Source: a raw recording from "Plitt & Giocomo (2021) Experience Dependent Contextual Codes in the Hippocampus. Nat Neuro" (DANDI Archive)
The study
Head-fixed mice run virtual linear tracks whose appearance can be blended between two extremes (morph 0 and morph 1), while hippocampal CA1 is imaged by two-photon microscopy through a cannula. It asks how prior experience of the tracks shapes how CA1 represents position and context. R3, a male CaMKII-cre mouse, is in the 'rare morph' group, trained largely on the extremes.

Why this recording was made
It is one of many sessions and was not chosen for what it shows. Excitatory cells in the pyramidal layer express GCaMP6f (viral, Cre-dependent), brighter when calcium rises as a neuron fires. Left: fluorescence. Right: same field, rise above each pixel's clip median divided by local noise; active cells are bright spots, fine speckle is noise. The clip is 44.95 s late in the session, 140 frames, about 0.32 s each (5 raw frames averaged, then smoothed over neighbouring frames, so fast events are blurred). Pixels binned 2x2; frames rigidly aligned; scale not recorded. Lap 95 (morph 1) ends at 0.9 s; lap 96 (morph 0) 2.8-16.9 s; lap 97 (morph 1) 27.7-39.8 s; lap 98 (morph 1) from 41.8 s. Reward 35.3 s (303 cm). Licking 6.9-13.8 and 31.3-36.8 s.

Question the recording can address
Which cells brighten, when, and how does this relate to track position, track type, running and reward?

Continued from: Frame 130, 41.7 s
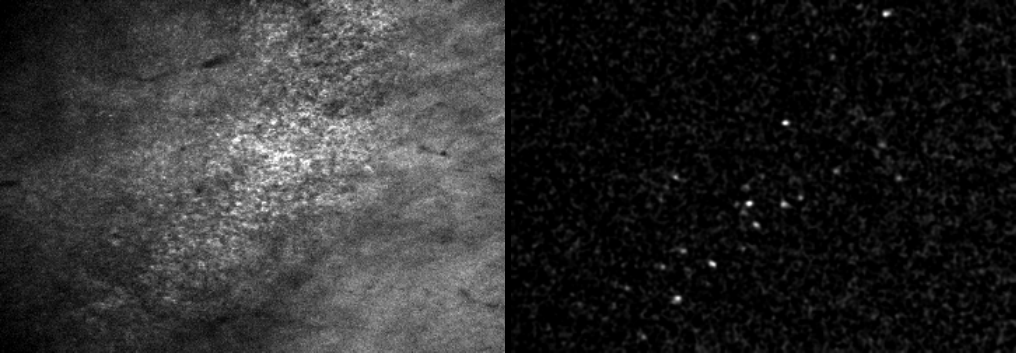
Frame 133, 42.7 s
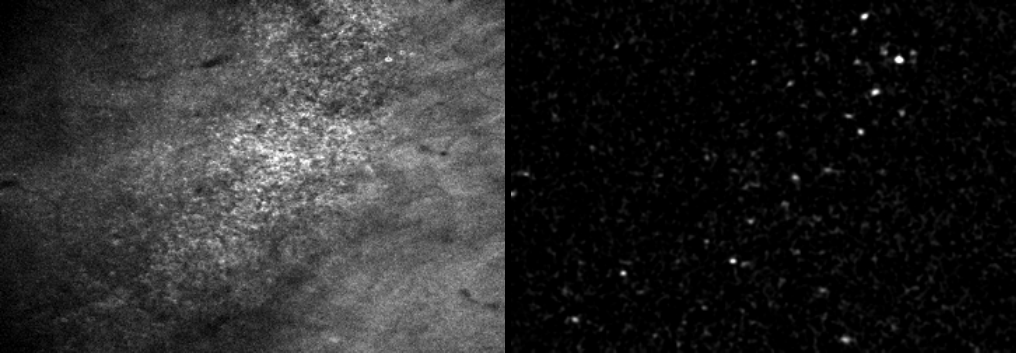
CA1 carries its between-lap ensemble across the start of lap 98 on morph 1 (41.8 s), then drops it as the track takes hold. The upper-end soma of 41.7 s is gone by 42.0 s, when a central pair and several lower-band neurons lead; the pair stays strong through 42.4 s, then nearly disappears by 42.7 s. Meanwhile several upper-band somata emerge at 42.4 s. By 42.7 s one is intense enough to stand out in raw fluorescence, another has strengthened just below it, and a third is active near the upper end, slightly apart from the cell of 41.7 s.

Several of the cells around the start also fired as lap 96 began on morph 0, so the ensemble correlation between the two starts is about 0.6, against none with the start of lap 97, which shares lap 98's morph. Laps 96 and 98 both followed gaps of about 2 s, lap 97 one of 10.8 s, so the starting ensemble depends more on the preceding gap than on the track. The resemblance to lap 96 fades within about 0.6 s, as expected if the new track's cues then take over.

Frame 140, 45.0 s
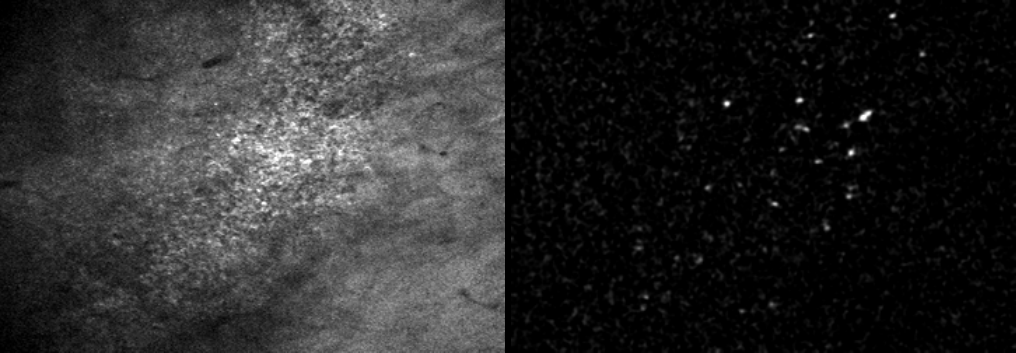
CA1 thins its early lap 98 ensemble, then recruits a wider one that partly repeats lap 97, as the mouse runs further along morph 1. The upper-band leader of 42.7 s holds through 43.0 s, fades by 43.3 s and is gone by 44.0 s, when only a few scattered somata stand out. By 44.3 s about ten are active; two central neurons then weaken by 44.6 s, while an elongated right-side signal, faint at 44.3 s, comes to dominate and an upper-left soma strengthens. The elongated signal has two lobes, so it may be two touching neurons or one soma with a dendrite.

A right-central neuron strong from 44.3 s also fired at 31.4-31.7 s, a central one at 44.0-44.3 s had fired at 30.1 s, and lap 97's leader of 31.0 s returns weakly. The ensemble's correlation with the same time into lap 97 climbs from near zero to about 0.45, while its correlation with lap 96 stays near zero. Both laps are then between roughly 150 and 240 cm, so this fits place fields tied to morph 1. It is a partial match on one pair of laps: lap 98's dominant right-side signal was not strong on lap 97.

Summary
CA1 represents the mouse's situation with a sparse, changing set of pyramidal neurons. From other work, excitatory input and local inhibition let each place cell fire in a restricted stretch of track, often in one context. GCaMP6f showed such sparse firing throughout: usually one to fifteen somata stood out, scattered through the layer, mostly for 0.6 to 2 s. On lap 96 (morph 0, 2.8-16.9 s) leadership passed between cells; fewer were active as the mouse slowed to 11 cm/s and licked, and more by 15.8 s as it sped up. Off the track the mouse ran on at 50-65 cm/s and turnover continued, yet the layer nearly fell silent at 25.2 s. On lap 97 (morph 1, 27.7-39.8 s) an upper-central neuron led at 28.5 s. Ensembles widened as the mouse slowed toward the reward site, quieted by 34.3 s, partly re-formed before delivery at 35.3 s, then fell to one lower-end neuron at 36.9 s before widening again by 38.2 s. The end of lap 97 and the gap after it reused the cells that closed lap 95. Lap 98 began with those gap cells, then partly repeated lap 97 (44.0-45.0 s).

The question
The movie answers in good part. Position and track type: ensembles at the ends of laps 95 and 97, both morph 1, correlated at about 0.4-0.6, and lap 96's end with neither. Laps 97 and 98, both morph 1, differed at first but converged to about 0.45 by 3.2 s, while lap 98 matched lap 96 only for the first 0.6 s. This supports context-dependent place coding, from few laps. Running: on and near the track, active-cell number rose with speed (rank correlation about 0.6 over 2 s bins), except that it widened during slowing before reward; speed alone cannot choose which cells fire. Licking alone does not explain the activity, because no strong cell spanned either bout. Reward delivery did not start the right-side neuron's firing, already rising from 34.3 s; with one reward, anticipation and position remain confounded.

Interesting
1. The same neurons fired in the same order after laps 95 and 97 (0-2.9 s and 39-42 s; correlation up to 0.8), running on into the next lap whichever track followed. A different set followed lap 96. I am confident of the recurrence, not its cause: track type, reward outcome, and time or distance run are confounded. The long gap after the unrewarded lap is probably a time-out. Comparing gaps after rewarded morph 0 laps, and regressing on time and distance, would separate these.

2. Lap 98 shared its preceding gap length with lap 96 and its track with lap 97, and its ensemble moved from resembling the first to resembling the second. The starting state may carry over from the gap until track cues select the map. Confidence is moderate, with one lap of each kind; many start-aligned laps sorted by gap and morph would test it.

3. CA1 nearly fell silent off the track while the mouse ran at about 60 cm/s (25.2 s), so locomotion does not keep the layer active by itself. Lack of track cues, or stronger inhibition, are candidates. Confidence in the lull is high, in the cause low. Imaging interneurons, and comparing long gaps across sessions, would help. Close neighbours firing in succession (26.5-27.8 s, 38.2-40.1 s), by contrast, were no commoner than expected by chance.

